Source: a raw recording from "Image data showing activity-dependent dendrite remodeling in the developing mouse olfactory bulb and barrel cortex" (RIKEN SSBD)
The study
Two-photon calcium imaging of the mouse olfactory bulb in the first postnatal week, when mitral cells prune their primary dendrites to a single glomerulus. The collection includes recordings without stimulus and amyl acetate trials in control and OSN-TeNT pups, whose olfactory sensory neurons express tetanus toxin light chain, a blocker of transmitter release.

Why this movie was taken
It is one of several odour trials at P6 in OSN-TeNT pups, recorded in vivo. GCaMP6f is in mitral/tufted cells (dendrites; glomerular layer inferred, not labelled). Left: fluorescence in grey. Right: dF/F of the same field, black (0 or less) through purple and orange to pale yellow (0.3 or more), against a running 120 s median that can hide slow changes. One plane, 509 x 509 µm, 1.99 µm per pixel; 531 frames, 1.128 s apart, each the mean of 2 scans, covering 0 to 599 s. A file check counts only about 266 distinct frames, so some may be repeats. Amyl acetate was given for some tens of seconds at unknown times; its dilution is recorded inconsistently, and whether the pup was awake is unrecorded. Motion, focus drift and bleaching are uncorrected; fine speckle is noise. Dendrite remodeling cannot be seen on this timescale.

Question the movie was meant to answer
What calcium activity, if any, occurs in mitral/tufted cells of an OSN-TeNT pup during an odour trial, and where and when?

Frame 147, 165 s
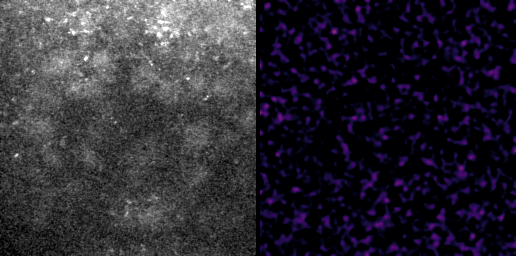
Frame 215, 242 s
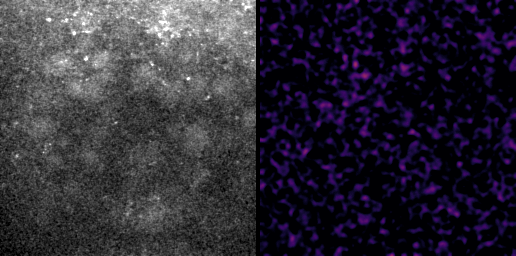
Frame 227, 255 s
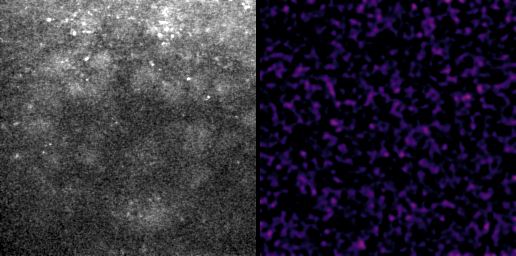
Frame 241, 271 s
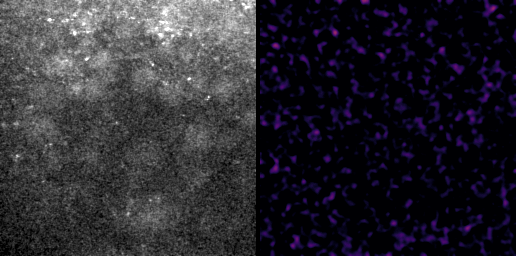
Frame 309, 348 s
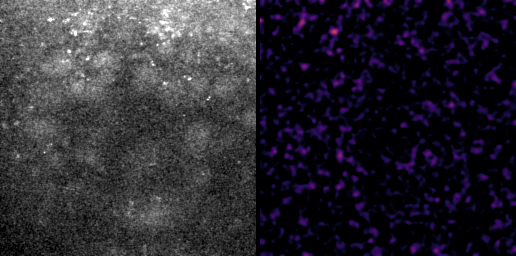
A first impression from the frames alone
One oblique zone brightens twice for tens of seconds across two glomeruli and the gap between them. The frames show a zone about 150 µm long, raised 12-15% before 158 s, and its middle raised 10-12% at about 440-490 s; it is visible in dF/F at 154 s and 479 s. The background predicts either silence, an odour response within one glomerulus, or single-glomerulus patchwork activity, and this zone matches none of them. The notes report a similar episode in one other trial. Inference: a few mitral/tufted dendrites or their lateral branches may fire for tens of seconds without sensory drive, or a vessel above the plane may narrow and lift its shadow. Equal fractional brightening of gap and tufts favours the vessel.

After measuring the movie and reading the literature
Repeating brightening, perhaps a vessel shadow lifting
A patch between two glomeruli in a newborn mouse's olfactory bulb brightens by about a tenth for tens of seconds, twice in this movie and once in another of the same pup; a third movie shows dimming there, so a vessel above the plane seems likelier than nerve cells, but no vessel was seen and no test separates the two.

The decisive test is missing: there is no calcium-insensitive channel or vessel dye, so neither a vessel nor calcium is shown. What follows is a weighing.

At P6 mitral/tufted activity is expected to fill single glomeruli (PMC11873734). Here an oblique patch lying mostly in the gap between two glomeruli brightens twice. Both brightenings are real: about 131-160 s and 424-503 s, 8-10% after black-level correction, same axis, the second almost wholly inside the first. Its smoothed core rise is matched by 0 of 101 shifted control masks, which overlap one another. The upper field falls 2.5-3.7% around event 2 and the Image0009 event, which adds to those ratios.

The rise recurs in 1 of 2 other movies of this pup, Image0009 at 205-248 s. In Image0014 the same ground instead dims: the core to -3.0%, the upper branch to -3.9%, beyond all shifted controls, while the right branch rises 5.2%. Dimming beyond controls is found in 1 of 3 movies.

In all 3 rises fine in-focus texture scales up: slopes 1.13-1.19, and 1.08-1.28 with masks taken from the other events, above every control in 9 of 9 pairings. Smooth added light would give about 1.02. This speaks against out-of-focus light, but not against in-focus dendrites rising together. What tips me toward a vessel is the dimming plus similar fractional change in gap and rim in event 2 and Image0009. I put it at about 0.6.

Several results go the other way. No vessel is resolved and the zone is not clearly darker at rest. Event 1 ends in about 2 s, suiting GCaMP6f, and its brightest pixels gain 14% against 7-9%. It holds fine structure absent from the static image. Puncta are uneven: 6 of 9 rise, 3 clearly. A gain-versus-added-light fit was mixed and poorly calibrated. The dips' own texture slopes are inconclusive. Sustained dendritic calcium therefore keeps about 0.22, and a local focus shift, untested, about 0.10.

The nearest paper I opened, PMC12119086, already reports vessel-shaped shadows in two-photon GFP maps of adult cortex. If the vessel reading holds, only an uncontrolled candidate in neonatal bulb is left as new. The probable source paper could not be read, and the record does not mention the zone. All counts come from one pup; nothing here extends to other OSN-TeNT pups or to controls.

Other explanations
1. Sustained calcium in mitral/tufted dendrites or lateral branches crossing the gap, about 0.22. For: texture scaling also follows if all in-focus dendrites rise together, so that test does not exclude it; event 1 ends abruptly; its brightest pixels gain most; uneven puncta; event 1 has reproducible fine structure absent from the static image (0.23 vs 0.04 +/- 0.05). Against: it must raise gap and rim alike, and the dips of Image0014 need a separate fall from a raised baseline.
2. Local focus or tissue shift, about 0.10. Could scale texture and go both ways; whole-field registration would miss it. Not tested locally.
3. Smooth out-of-focus or other-cell light, about 0.05. Against: texture slopes. For: Image0009 fit in a check.
4. Noise, bleaching, duplicate frames, display scaling as sole cause: under 0.02. Unassigned: about 0.01.
5. Odour drive, which could underlie 1 or the vessel: untestable, times unknown.

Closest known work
Nearest: PMC12119086 (opened, passages). Same: apparent two-photon fluorescence rises with vasoconstriction, and some maps look like vessels just above the plane (text and caption of Figure 4 supplement 3A; figure not seen). Differs: adult cortex, GFP, locomotion averages. Left as new if the vessel reading is right: only an uncontrolled candidate case in neonatal bulb.
PMC11873734 (opened, passages): same tissue and indicator; activity independent of sensory input; patterns are waves or single glomeruli, not an off-glomerulus zone.
PMC12017770 (not opened, abstract only): strong neuronal firing can constrict arterioles; a lead only.

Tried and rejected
Duplicate frames: rejected. Mask-selection bias in the texture test: checked with cross-event masks; it inflated Image0009 (1.18 to 1.08-1.09) but left every slope above controls. Hand-picked dips of about 5% in Image0014: windows and patches were chosen after looking, so replaced by the unselected -3.0% and -3.9% of; the three dips are not claimed separately. Gain versus added-light fit: unusable, mixed sign. Residual fine structure: event 1 above controls, event 2 0.42 vs 0.13 +/- 0.20, Image0009 at control level. Principal components show the zone but no vessel tree. No whole-glomerulus transient was found as a calcium comparison, so a real-calcium positive control is lacking.
Processing: each frame averages 2 scans of one plane, lightly smoothed. That could blur edges or hide faster flicker but would not make a fixed local zone. Relative changes depend on an estimated black level; texture slopes do not. The running-median dF/F panel was not used for measurement.

